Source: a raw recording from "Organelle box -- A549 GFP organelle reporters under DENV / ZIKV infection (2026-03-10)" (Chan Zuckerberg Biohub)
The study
Live A549 human lung adenocarcinoma cells, each well carrying one GFP-tagged organelle marker, were imaged in 3D every 6 h on a spinning-disk confocal, in two uninfected wells, a Dengue virus well and a Zika virus well. With this marker there are 16 Zika fields (well D5), 16 Dengue fields (C5) and 29 uninfected fields (A5, B5).

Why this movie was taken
It is one field of the Zika well, part of a systematic collection and not chosen for what it shows; it may be uneventful. Left panel: GFP-tagged G3BP1, a marker for stress granules, as a maximum projection that may not span the cells' whole depth (gamma 0.7; the brightest parts can saturate). Right panel: label-free phase of the same field, one plane. Four frames, at 0, 6, 12 and 18 h after the first frame; filming began a few hours after virus was added, exact delay and dose not given. 0.353 µm per pixel. No channel reports which cells are infected. Cells can move, divide or detach unseen between frames. No correction for bleaching, drift or focus; fields of one well may overlap and are not independent replicates.

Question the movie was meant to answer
Over 18 h in a Zika-infected well, do the distribution of G3BP1 and the shape and number of the cells change or stay the same, and how does this compare with the uninfected and Dengue wells?

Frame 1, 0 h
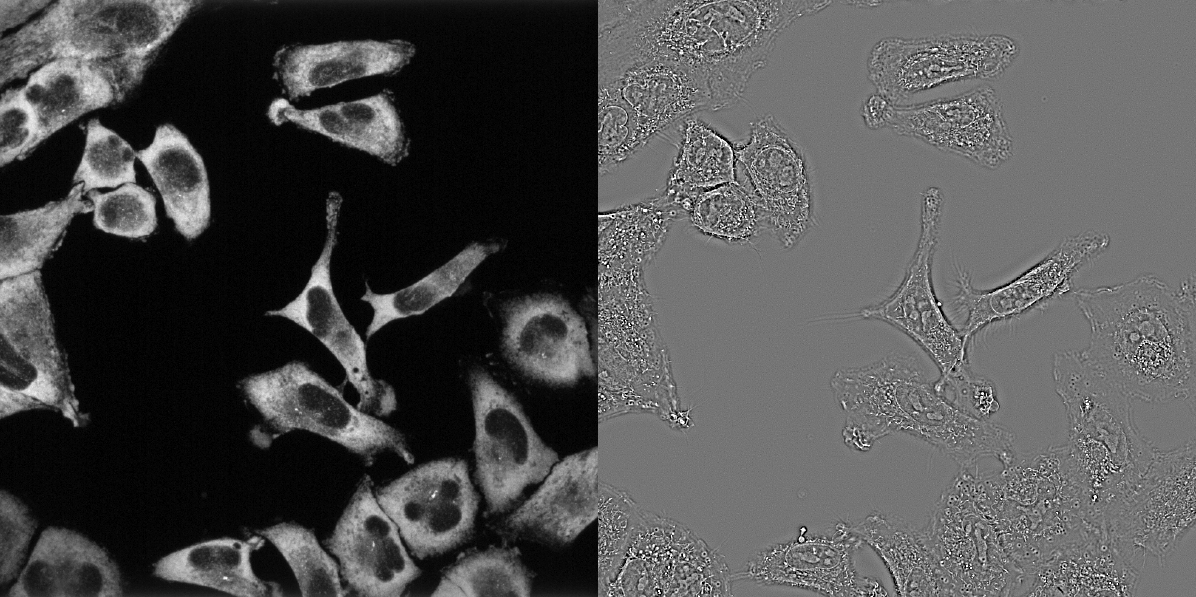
These are A549 lung epithelial-type cells carrying GFP-tagged G3BP1, an RNA-binding protein that normally stays dispersed in the cytoplasm. When stress kinases phosphorylate eIF2α, translation initiation stalls, and G3BP1 binds the mRNA released from ribosomes and condenses with it into stress granules. Zika virus replicates on ER membranes and makes double-stranded RNA, which can activate one such kinase, PKR. In other work, however, flaviviruses often restrain granule assembly, and Zika capsid protein associates with G3BP1. The well therefore tests whether infection condenses G3BP1, leaves it dispersed, or damages the cells.

At this first time point, the cells look largely unstressed by this marker. G3BP1 fills the cytoplasm and is mostly excluded from the nuclei, several of which are lobed or fragmented in outline. A few cells hold one or several tiny bright G3BP1 foci near the nucleus, too sparse to indicate a full granule response; they could be small granules or background aggregates of the tagged protein. The cells are attached and spread in a sparse culture, some flat and broad, others spindle-shaped with long processes, and a few end in granular knobs, probably retracting edges. Nothing here shows which cells are infected.

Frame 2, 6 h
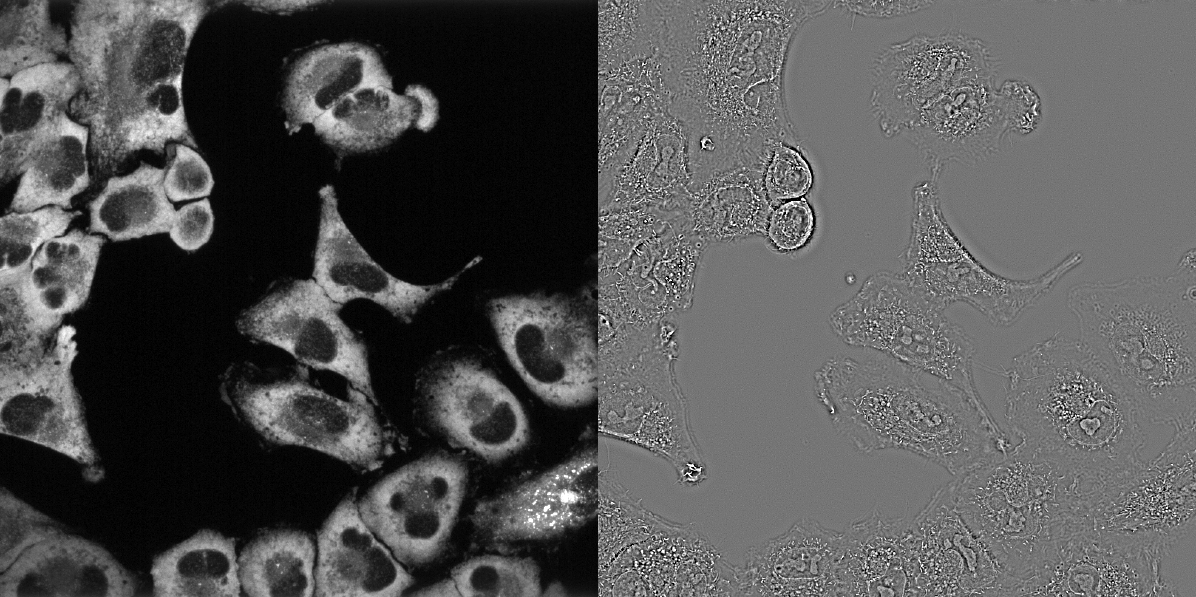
One cell has condensed much of its G3BP1, while the others keep it dispersed. At the lower right edge, a cell is packed with dozens of bright G3BP1 foci and one dense clump, where the cell seen at 0 h had an almost even cytoplasm; if it is the same cell, its diffuse G3BP1 has dimmed too. This looks like a stress granule response, in which mRNA stalled at initiation gathers with G3BP1. The cell is still spread, so the granules come without visible collapse. PKR sensing viral RNA could be the trigger, but another stress could do the same, and nothing shows this cell is infected. Its neighbours' lack of granules could mean they are uninfected, at an earlier stage, or restrained by the virus.

A second change is quieter. In several granule-free cells a rounded zone poor in G3BP1 lies against one side of a bent or bean-shaped nucleus, most clearly in a broad cell above the granule-filled one. In other work on A549 cells, Zika replication vesicles and modified ER cluster on one side of the nucleus at the microtubule-organizing centre [PMC13288479], so these zones may be viral compartments. Golgi and ER fill the same place in healthy cells, though, and lobed nuclei were already present at 0 h.

Cells have also spread and made new contacts, and two small, rounded, equal-sized cells side by side, each with a nucleus, are probably daughters of a division between frames.

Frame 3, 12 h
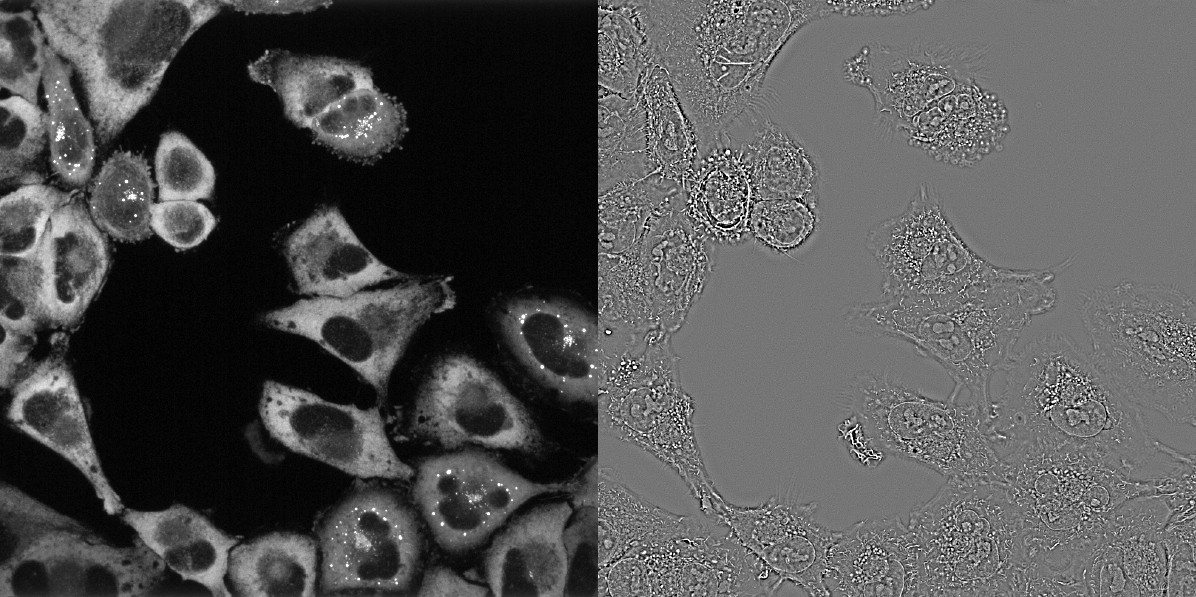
Granules now fill several scattered cells, six clearly and perhaps one more at the top edge, so stress is probably being triggered cell by cell. The trinucleate-looking cell, the lobed-nucleus cell touching it below, and a cell at the right edge, all nearly even at 6 h, now hold round G3BP1 granules around their nuclei plus a cluster of finer foci beside them. Their diffuse G3BP1 has fallen by roughly a quarter to a third, while most granule-free neighbours changed by less than a fifth, which fits recruitment into granules. Faint juxtanuclear foci were present at 6 h both in these cells and in one that stayed dispersed, so they do not predict the response.

Responding and non-responding cells touch, as in the upper pair, which argues against a uniform stress across the well. Two uninfected fields show no such granules at this time, so a virus-linked cause is favoured. In other work on Zika-infected A549 cells, eIF2α phosphorylation depends on PKR and begins only after 12 h of infection [PMC10653888], a delay that would suit this timing; that study found no translation arrest with Zika, so granules here need not mean a full shutdown. Most responders remain spread. One beside the probable daughters is rounded with a knobbly edge, but uninfected cells show such edges too, so this is not a sign of damage.

The pale zones against bent nuclei are now plainer in several granule-free cells. The earlier granule-filled cell can no longer be identified, so its outcome is unknown.

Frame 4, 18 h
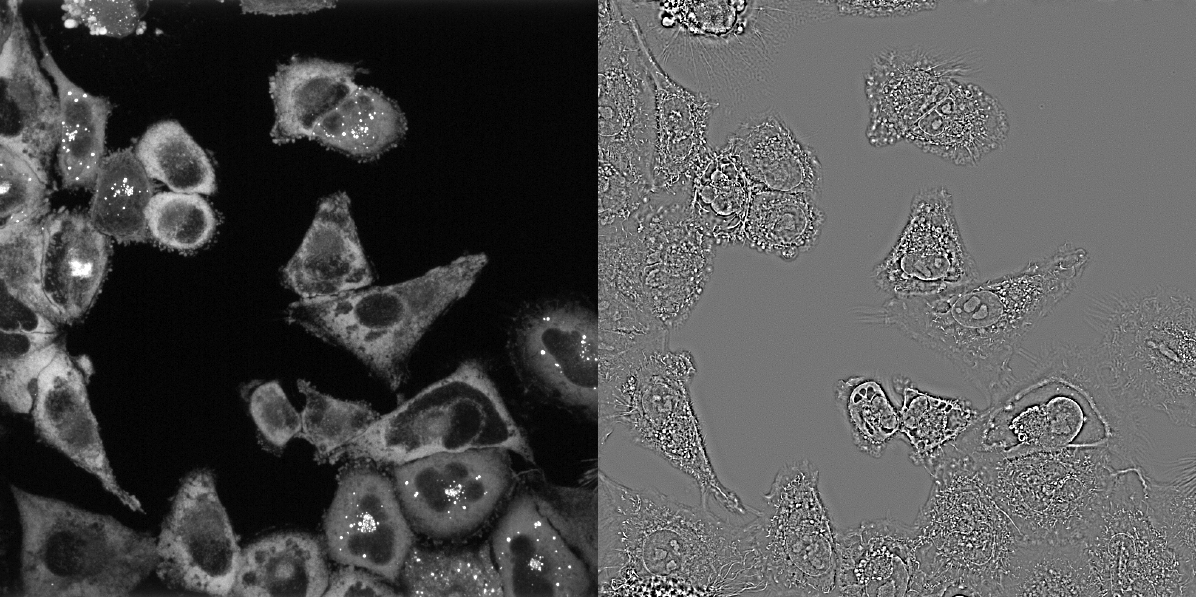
The granule response has persisted and recruited more cells, about eleven now, while other cells show a different kind of damage. The elongated cell and its rounded neighbour beside the probable daughters hold granules at both 12 h and 18 h, so stress is probably sustained or recurring; granules could dissolve and re-form between frames. The neighbour remains attached.

A cell below them, granule-free at 12 h, now packs G3BP1 into one compact mass inside the zone that its crescent-shaped nucleus bends around, and a cell at the left edge has a similar mass. Another Zika field and a Dengue field also contain juxtanuclear masses. In other work G3BP1 colocalizes with Zika double-stranded RNA [PMC6613768], so G3BP1 may be gathering at replication sites, though a protein aggregate is possible.

Damage is most striking in cells without granules. In the lower centre, one G3BP1-free vacuole, about 40 µm across, wraps around the nucleus and its juxtanuclear zone where a broad cell with such a zone lay at 12 h. Beside it, two small, touching, vacuole-bearing bodies replace a spread cell, which has shrunk, divided or been joined by another. Smaller holes appear in the two cells above. Zika can cause paraptosis-like vacuolization elsewhere [PMC7508361], which would fit. At the top edge, where a broad granule-free cell lay, a rounded cell trails retraction fibres; its bright lumps are mostly surface blebs, with small granules inside. Two uninfected fields show neither granules nor such large vacuoles, so virus is the likelier cause, but infection is unmeasured.

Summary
G3BP1 stays dispersed while translation runs. When initiation stalls, it gathers with released mRNA into stress granules, so its pattern reports stress in each cell. At 0 h nearly all cells kept it dispersed, with sparse foci like those in uninfected fields. By 6 h one cell at the lower right edge was full of granules, and several others had a G3BP1-poor zone against a bent nucleus. Six or seven cells held granules at 12 h and about eleven at 18 h, many beside granule-free neighbours. The trinucleate-looking cell and two beside the probable daughters held granules at both times, so their stress was probably sustained or recurring. Diffuse G3BP1 fell by a quarter to a third in three responders, consistent with recruitment. Most responders stayed spread. By 18 h damage had appeared mainly in granule-free cells: a single vacuole wrapped one nucleus, and a spread cell gave way to two small vacuolated bodies. A rounded, blebbing cell at the top edge did hold small granules. Late PKR activation by viral RNA would explain scattered, asynchronous granules, but neither infection nor PKR activity was measured.

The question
Largely answered in outline. G3BP1 distribution changes here: dispersed at 0 h, condensed in one cell at 6 h, then in a growing minority at 12 and 18 h. Two more Zika fields and one Dengue field also gained granule-filled cells, mostly by 12 to 18 h, whereas two uninfected fields from separate wells kept G3BP1 dispersed for all 18 h, with only tiny foci. Imaging and the tagged protein alone therefore do not produce the granules, and the response is not specific to Zika. Shape changes less consistently: most cells remain attached, and vacuolation, shrinkage and rounding affect a few by 18 h. Vacuolated cells are also plain in the other Zika fields, but comparably large vacuoles are absent from the two uninfected ones. Cell number shows no collapse; cell-covered area rose from 39 to 50% of the field by 12 h and was 48% at 18 h, while in the two uninfected fields it nearly doubled over 18 h. Another Zika field kept rising, from 52 to 72%, so slowed growth is not established. There is one virus well of each kind and infection is unmarked, so well effects and bystander stress are not excluded.

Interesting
1. Granules seem to gather centrally. In the trinucleate-looking cell and the lobed-nucleus cell touching it below, a fine juxtanuclear cluster already existed at 12 h; the brightest 5 µm-radius patch held about a third and a quarter of granule signal then, and 60 to 70% at 18 h. Microtubule transport and fusion could do this, or new granules could form there. Moderately sure of the pattern; test with minute-scale imaging and nocodazole.

2. Juxtanuclear zones may precede two outcomes. The cell vacuolated at 18 h apparently had a paler zone against an indented nucleus at 6 and 12 h; another bent-nucleus cell formed a compact G3BP1 mass inside its zone. Viral compartments beside the nucleus are plausible, as Zika vesicles cluster there in A549 cells [PMC13288479], but Golgi or ER is possible and fainter zones occur in uninfected cells. Low to moderate confidence; stain for dsRNA, NS3, ER and lysosomes, with electron microscopy.

3. Granules and vacuoles mostly occupy different cells, here and in another Zika field. Cells that mount granules may limit viral membrane growth, or the two may be successive or alternative stages. The probable daughters stayed granule-free beside a responder, yet the lower one has a juxtanuclear zone by 18 h, so they need not be uninfected. Low confidence; track single cells with a viral reporter and phospho-eIF2α staining, comparing sisters with unrelated neighbours.

